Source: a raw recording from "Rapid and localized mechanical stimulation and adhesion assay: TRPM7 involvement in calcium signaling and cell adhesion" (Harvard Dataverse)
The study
The authors vibrate the gel beside single human umbilical vein endothelial cells (HUVECs) with a glass probe and record intracellular calcium. One series varies the gel coating; another compares TRPM7 siRNA with non-targeting siRNA.

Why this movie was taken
It is one of many recordings in the coating series, from the fully coated control condition (Sulfo-SANPAH-activated, fibronectin-coated 20 kPa polyacrylamide; no siRNA, from the file name), at 37 C. Left: DIC. Right: same field, YPet/ECFP ratio of the Cameleon calcium sensor (higher = more calcium), log colour scale: blue <=1.5, cyan 2.0, green 2.7, yellow 3.7, red >=5. Brightness follows sensor fluorescence; colour in dim areas is unreliable. 40x widefield; pixel size not recorded (about 0.4 µm, inferred). 20 unevenly spaced frames at 0, 30, 60, 90, 120, 229, 235, 243, 252, 262, 272, 282, 292, 302, 312, 322, 352, 382, 412, 442 s. The stimulus falls in the imaging pause between frames 5 and 6: per the paper, the probe was set on the gel 6 µm from the cell edge, briefly vibrated (about 207 Hz) and lifted. The vibration is not filmed and the probe position is not logged. Fluorescence was smoothed and background-subtracted; no bleach or drift correction. The recording was not selected and may be uneventful.

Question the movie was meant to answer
Does the calcium ratio differ before and after the vibration, and if so where in the cell and with what time course?

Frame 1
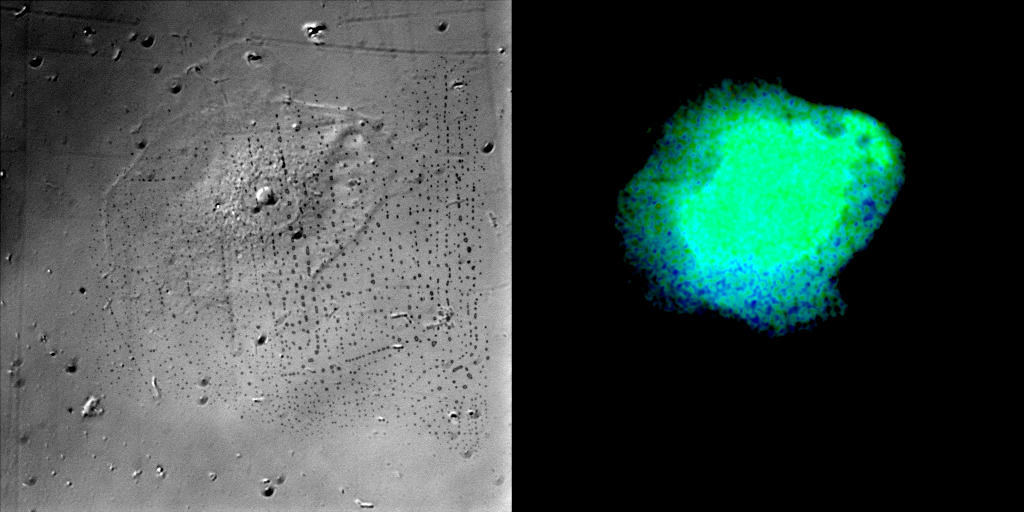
A single endothelial cell is resting on a fibronectin-coated gel, with low, fairly even calcium before any mechanical challenge. Its integrins grip the fibronectin and couple through focal adhesions to contractile actin, so gel movement can pull on both cytoskeleton and membrane. In resting endothelial cells, pumps in the plasma membrane and ER hold cytosolic calcium near 100 nM, against millimolar calcium outside and a large ER store. Stretch can open cation channels, TRPM7 being the study's candidate, and entering calcium may be amplified by IP3-receptor release from the ER; in earlier gel-vibration work on HUVECs, blocking either step turned most whole-cell responses into local ones (PMC3203865). Cameleon reports this because calcium-bound calmodulin folds the sensor and raises FRET from ECFP to YPet. The vibration will test whether force transmitted through these adhesions raises calcium, and whether the rise starts locally.

The cell is well spread, with a thick, granular, organelle-rich centre around the nucleus and a thin surrounding lamella. The ratio is about 2.1 to 2.4 across the centre, with no hotspot or wave, consistent with rest, although one frame cannot exclude slow activity. A lobe at one edge reads slightly higher, near 2.3. The broad lamella opposite averages about 2.0. It carries more sensor than the other thin margins yet reads lower, so sparse sensor explains its speckle better than its low average, which could be a small standing difference or uneven background.

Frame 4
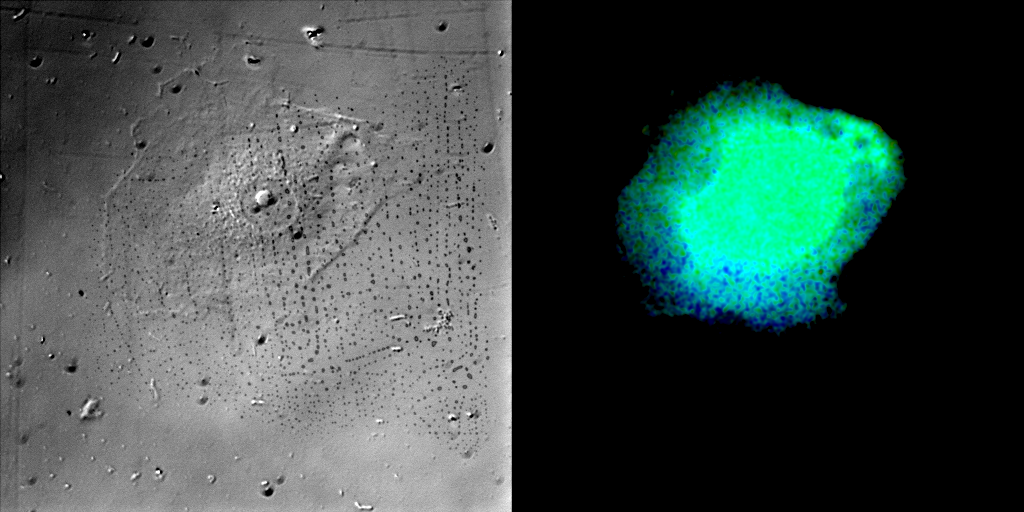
The cell stays at its calcium set point before stimulation, with leak and influx balanced by pumping into the ER and out across the plasma membrane. By the recording schedule this fourth frame is at 90 s. Across all four samples the centre averages 2.22 to 2.25, with no spike, wave or steady drift. Endothelial cells can oscillate spontaneously, so this quiet baseline makes a later jump easier to attribute to the vibration, although brief events between 30 s samples would be missed.

The marginal lobe's excess has mostly gone from its sensor-rich part, which now matches the centre to within about 1%, and survives only along its dim outer rim, where thickness and background weigh most. Speckles in the broad lamella reshuffle from frame to frame, supporting noise rather than calcium microdomains.

The cell is not static mechanically. The lobe is drawing in, its sensor-filled area down by about a tenth since the start, while one stretch of the broad lamella's margin has crept outward by roughly 3 to 4 µm and fine ridges have formed along it, probably through actin ruffling. The cell therefore remodels its edge before any vibration.

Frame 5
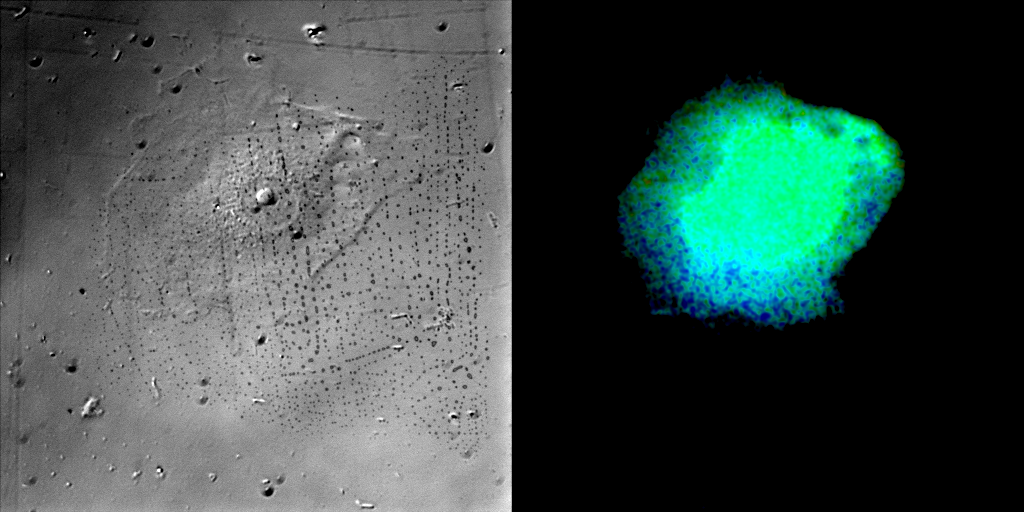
The cell did not visibly change its calcium state, so it enters the stimulus pause at rest. By the recording schedule this fifth frame is at 120 s, the last before the vibration. The thick centre still averages about 2.23. A slight tilt across it, lower toward the broad lamella, has been present throughout and is too small to call a calcium gradient. Two minutes of steady readings suggest that leak and pumping remain balanced, with no sign of slow sensor drift that could pass for a response.

The marginal lobe's sensor-rich part reads the same as the centre, with any excess confined to its dim rim, and the same small low-sensor patches persist within it. These are probably thin spots or vacuoles that exclude the cytosolic sensor, so local cell structure shapes the pattern there.

The next frame comes 109 s later, so a brief transient during or just after the vibration could rise and decay unseen.

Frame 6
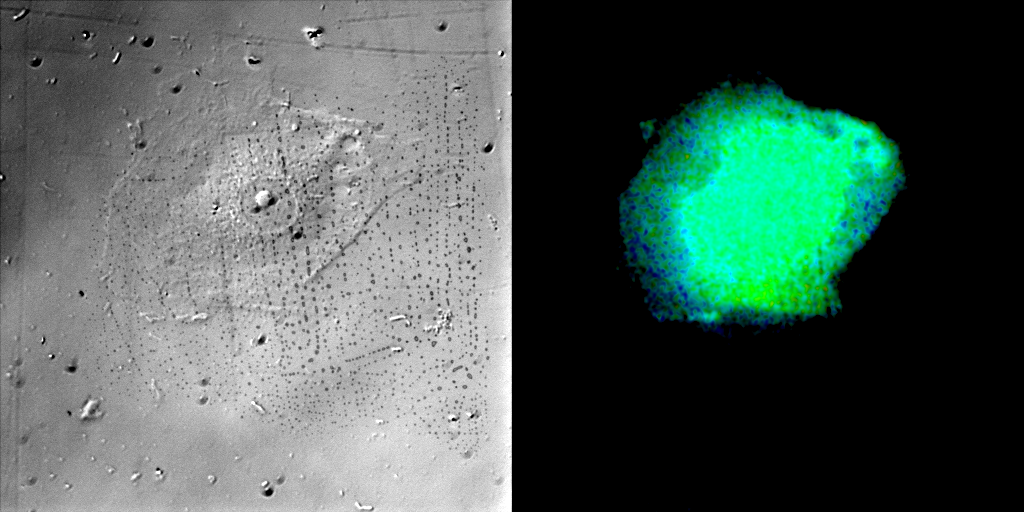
The cell emerges from the stimulus pause with calcium raised on one side rather than throughout. By the schedule this sixth frame is at 229 s, the first after the vibration. The broad lamella opposite the lobe, previously about 2.0 and speckled, now reads about 2.4 to 2.7, highest near its edge. The rise is graded: it runs roughly 30 µm inward and lifts the adjoining flank of the cell body from about 2.1 to 2.3, while the far two thirds of the cell stay within about 1% of baseline. This reverses the earlier tilt. A smooth decline away from one margin is what local entry through stretch-opened channels and diffusion would give, with or without some ER release. Earlier gel-vibration work on HUVECs found such one-sided rises in a fifth of untreated cells and whole-cell rises in the rest, with the local ones nearest the probe (PMC3203865). The entry route is unseen here, and so is whether this frame catches a rise beginning or the remnant of a larger transient.

The same margin also carries more sensor signal and a sharper ridge, so it has probably thickened by ruffling. One stretch has moved outward by about 2 µm while its neighbours have drawn back slightly. Better signal could account for a small part of the ratio change, but not for its reach into the thick cell body. A small sensor-containing protrusion also appears at another thin margin.

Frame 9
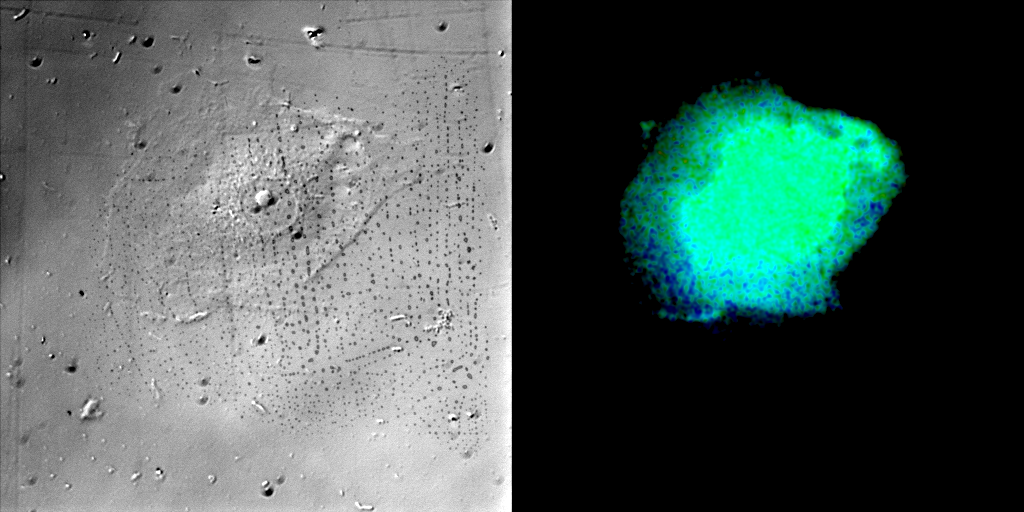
The cell clears its local calcium rise within seconds, and nothing spreads from it. By the schedule these frames cover 229 to 252 s. In the lamella and adjoining cell body the ratio loses over four fifths of its excess by 235 s, but a small residue remains in the same place before levelling off at 243 s, near 2.05. The far side of the cell stays flat, so no regenerative wave is visible after the pause. Because the excess shrinks in place over two frames, this is better read as the tail of a real calcium transient than as a one-frame optical disturbance.

A fast local fall suits a thin lamella, where membrane and ER pumps act on little cytoplasm and calcium can diffuse into the larger cell body. This probably means brief influx had ended without recruiting cell-wide ER release, though an earlier, larger peak could have gone unseen.

The lamella stays about 2% above its old baseline. It also still carries more sensor than before the pause, so a lasting change in thickness probably explains that remainder. The marginal ridge persists and a curved fold sharpens behind it, probably ruffling, while the main rise has gone, so thickening cannot explain the peak itself.

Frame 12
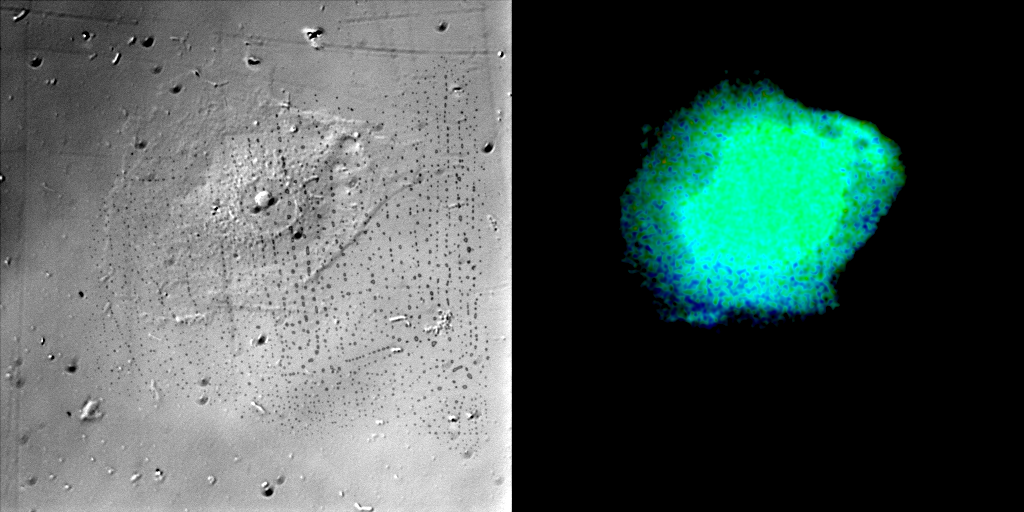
The cell has settled back into calcium balance, with no second rise following the brief local transient. By the schedule these frames cover 252 to 282 s. The centre averages about 2.2 and the broad lamella stays speckled near 2.05. A reading about 1% lower at 272 s spans the whole cell and largely reverses by 282 s, so it is probably measurement variation rather than a calcium event. The slight tilt toward lower ratio at the lamella is back. About half a minute of stability argues against delayed ER release or oscillations, though not against an earlier peak during the pause.

The lamellar margin keeps remodelling: its ridge shortens and the fold behind it fades, as expected if actin ruffles are flattening or being drawn back. Because the ratio does not follow, this turnover needs no sustained calcium rise.

The lobe now reads level with the centre or slightly below it, so its early excess has gone, and it continues to draw in. Its persistent low-sensor patches lie near rounded structures in DIC, supporting vacuoles that exclude sensor.

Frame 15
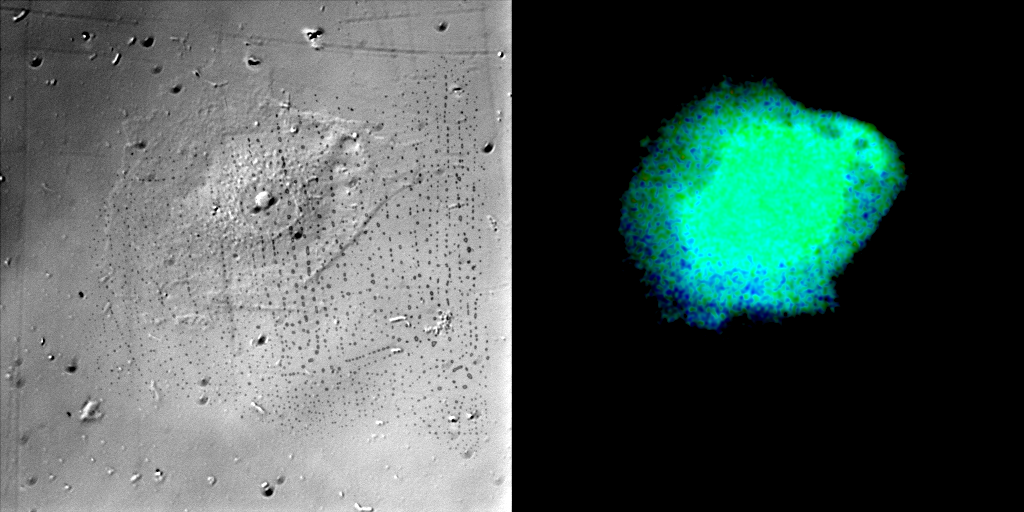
The cell stays at its resting calcium set point, with no delayed response up to about 80 s after the first post-stimulus frame. By the schedule these frames cover 282 to 312 s. The centre averages 2.22 to 2.23 and the lobe reads about the same. This continued quiet weighs further against slow ER release or store-operated entry large enough to raise calcium across the cell.

The broad lamella holds steady in both sensor signal and ratio, near 2.0 to 2.05. Its speckle comes and goes between frames without a trend or a coherent front, as noise would. The ridge in DIC fades while the lamella's sensor content does not fall, so a narrow ruffle is probably flattening without the whole sheet thinning. The stretch of margin that had pushed out earlier creeps on by another micrometre or so, while the adjoining edge holds still. This remodelling proceeds without a resolvable calcium rise, so the only candidate response remains the one-sided transient at 229 to 235 s.

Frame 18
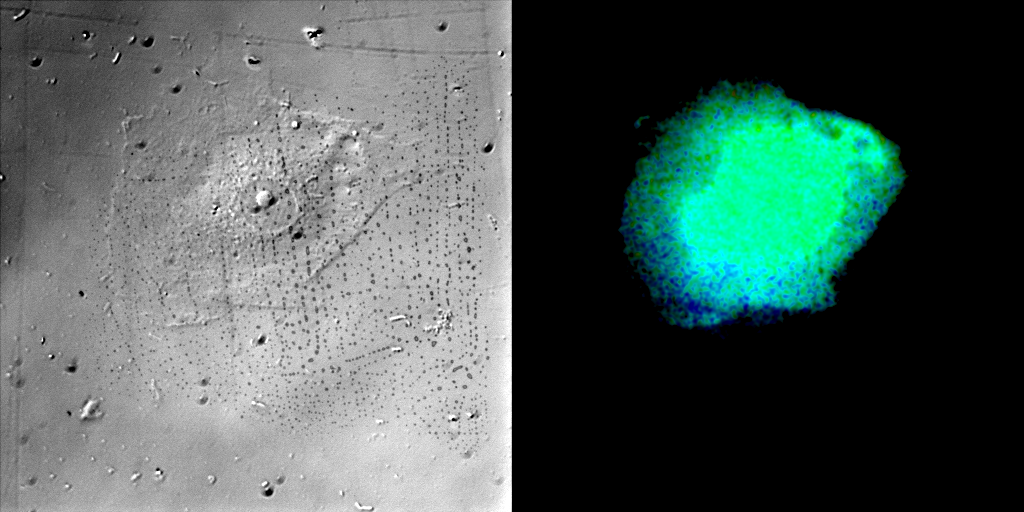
The cell keeps its calcium at the resting set point while its thin margin goes on remodelling. By the schedule these frames cover 312 to 382 s, so the quiet now extends to about two and a half minutes after the first post-stimulus frame. The centre stays within about 1% of its earlier level, with the familiar slight tilt toward lower ratio at the lamella, which argues against late oscillations or slow store-driven entry, although samples are again 30 s apart from 322 s and brief spikes could be missed.

At the broad lamellar margin, a fainter ridge re-forms in DIC by 382 s, and the edge on either side of the outward bulge catches up with it, so the contour smooths. The earlier flattening was one phase of a ruffling cycle. The ratio there stays low and speckled. On another thin margin, the small sensor-containing process seen after the pause had shrunk and now returns as a curved strand just beyond the main outline, probably a ruffle or fine protrusion joined by cytoplasm too thin to register. Neither change comes with a coherent calcium rise. The broad margin was already moving before the vibration, so its activity is probably constitutive. The process became clear only after the pause, so its cause is open.

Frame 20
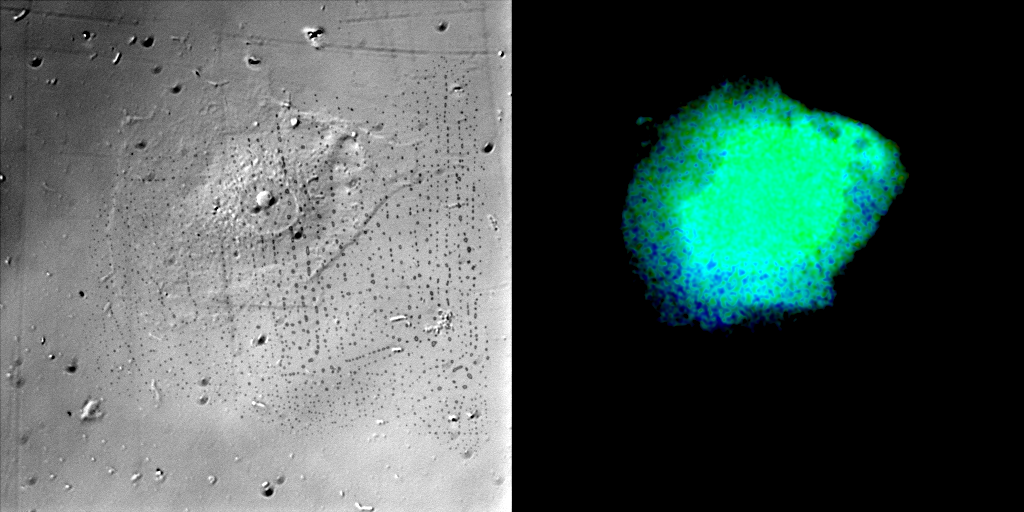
The cell ends the recording at its resting calcium set point, with influx and pumping still balanced. By the schedule these frames cover 382 to 442 s. The centre averages about 2.24 to 2.25, as it did before the vibration, and the thin flanks are unchanged.

The thin margin keeps cycling: the lamellar ridge in DIC fades again by 442 s, and the fine process on another margin lengthens at 412 s, when it visibly joins the cell, then shortens, as expected of short-lived actin protrusions. The lobe ends with about a quarter less sensor-filled area than at the start, having drawn in slowly since before the stimulus. The broad lamella has also reshaped, one part advancing and the adjoining part withdrawing by about 4 µm or more each.

Over the whole movie, the cell shows no lasting or cell-wide calcium response. It shows one local transient, graded from the lamellar margin into the nearby cell body at 229 s and nearly gone by 235 s. Its shape and two-frame decay make a real calcium rise more likely than a disturbance. A larger peak during the pause remains possible, and nothing here tests TRPM7's role.

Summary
The endothelial cell grips fibronectin through integrins, so gel motion can load its adhesions, actin and membrane. In this cell type, vibration lets calcium in through stretch-gated channels, PLC and ER release can make the rise global (PMC3203865), and pumps restore rest; none of these steps is directly visible here.

From 0 to 120 s the thick centre averaged a steady 2.22 to 2.25. After the unfilmed vibration (120 to 229 s), the broad lamella opposite the lobe read about 2.4 to 2.7 at 229 s, up from 2.0, and the rise graded roughly 30 µm inward into the adjoining cell body. Over four fifths of the excess was gone by 235 s, and it levelled off near 2.05 by 243 s. The far side never rose, and the centre stayed at its old level to 442 s, without a wave, oscillation or late rise.

Meanwhile the margin remodelled. A faint lamellar ridge was present before the vibration, sharp at 229 to 262 s, weak at 312 s, re-formed by 382 s and faded by 442 s, probably through actin ruffling. One part of that margin advanced and its neighbour withdrew by about 4 µm or more each. The cell stayed spread and attached.

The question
Yes, the ratio differs, briefly and locally. The third of the cell containing the broad lamella rose by about 15% at 229 s, the opposite third by less than 1%. Earlier gel-vibration work divided cells into thirds and called a rise local if it exceeded 10% near the probe and was less than half as large at the far end; 20% of untreated HUVECs responded that way (PMC3203865). This cell fits that pattern if the probe was beside the broad lamella. In that earlier set-up the probe sat on the corresponding side of the image, and other recordings in this collection begin their rises on that side, which supports the placement without proving it.

The decay over two frames, its spread into thick cytoplasm and similar local transients in other recordings make noise or an optical disturbance unlikely. Onset and true peak cannot be timed because the pause hides 109 s and the vibration's exact moment, so a larger or wider earlier rise is possible. A remaining offset of about 2% in the lamella accompanies extra sensor there and is probably a thickness effect. Channel identity is untested.

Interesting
1. A response that stayed local on full coating. Other fully coated cells in this collection showed a rise across half the cell or a wave through all of it. This cell may have had weak stimulation, weak IP3-driven ER release, or a wider rise that ended unseen. Moderate confidence that it is local at 229 s. Test with imaging through the vibration, a logged probe position and thapsigargin or U73122.

2. Margin remodelling without a matching calcium change. The ridge and edge movement start before vibration and continue while the ratio stays low, suggesting constitutive, perhaps Rac-driven actin turnover. Moderate confidence, though small calcium signals could hide in noise. Test with LifeAct and a membrane-targeted calcium sensor, with and without Rac inhibition or BAPTA loading. A fine process on another margin, clear only after the pause, shrinks by about 302 s and returns by 382 s; its link to the vibration is low confidence and needs sham stimulation.

3. The lobe draws in. Its sensor-filled area falls by about a quarter from the first frame to the last, and its ratio, slightly above the centre at 0 s, ends level or just below. Signal in another thin margin does not fall, so bleaching alone is unlikely; slow retraction or thinning fits better. It starts before the vibration, so it is probably unrelated. Moderate confidence. Test with a volume marker and unstimulated controls.

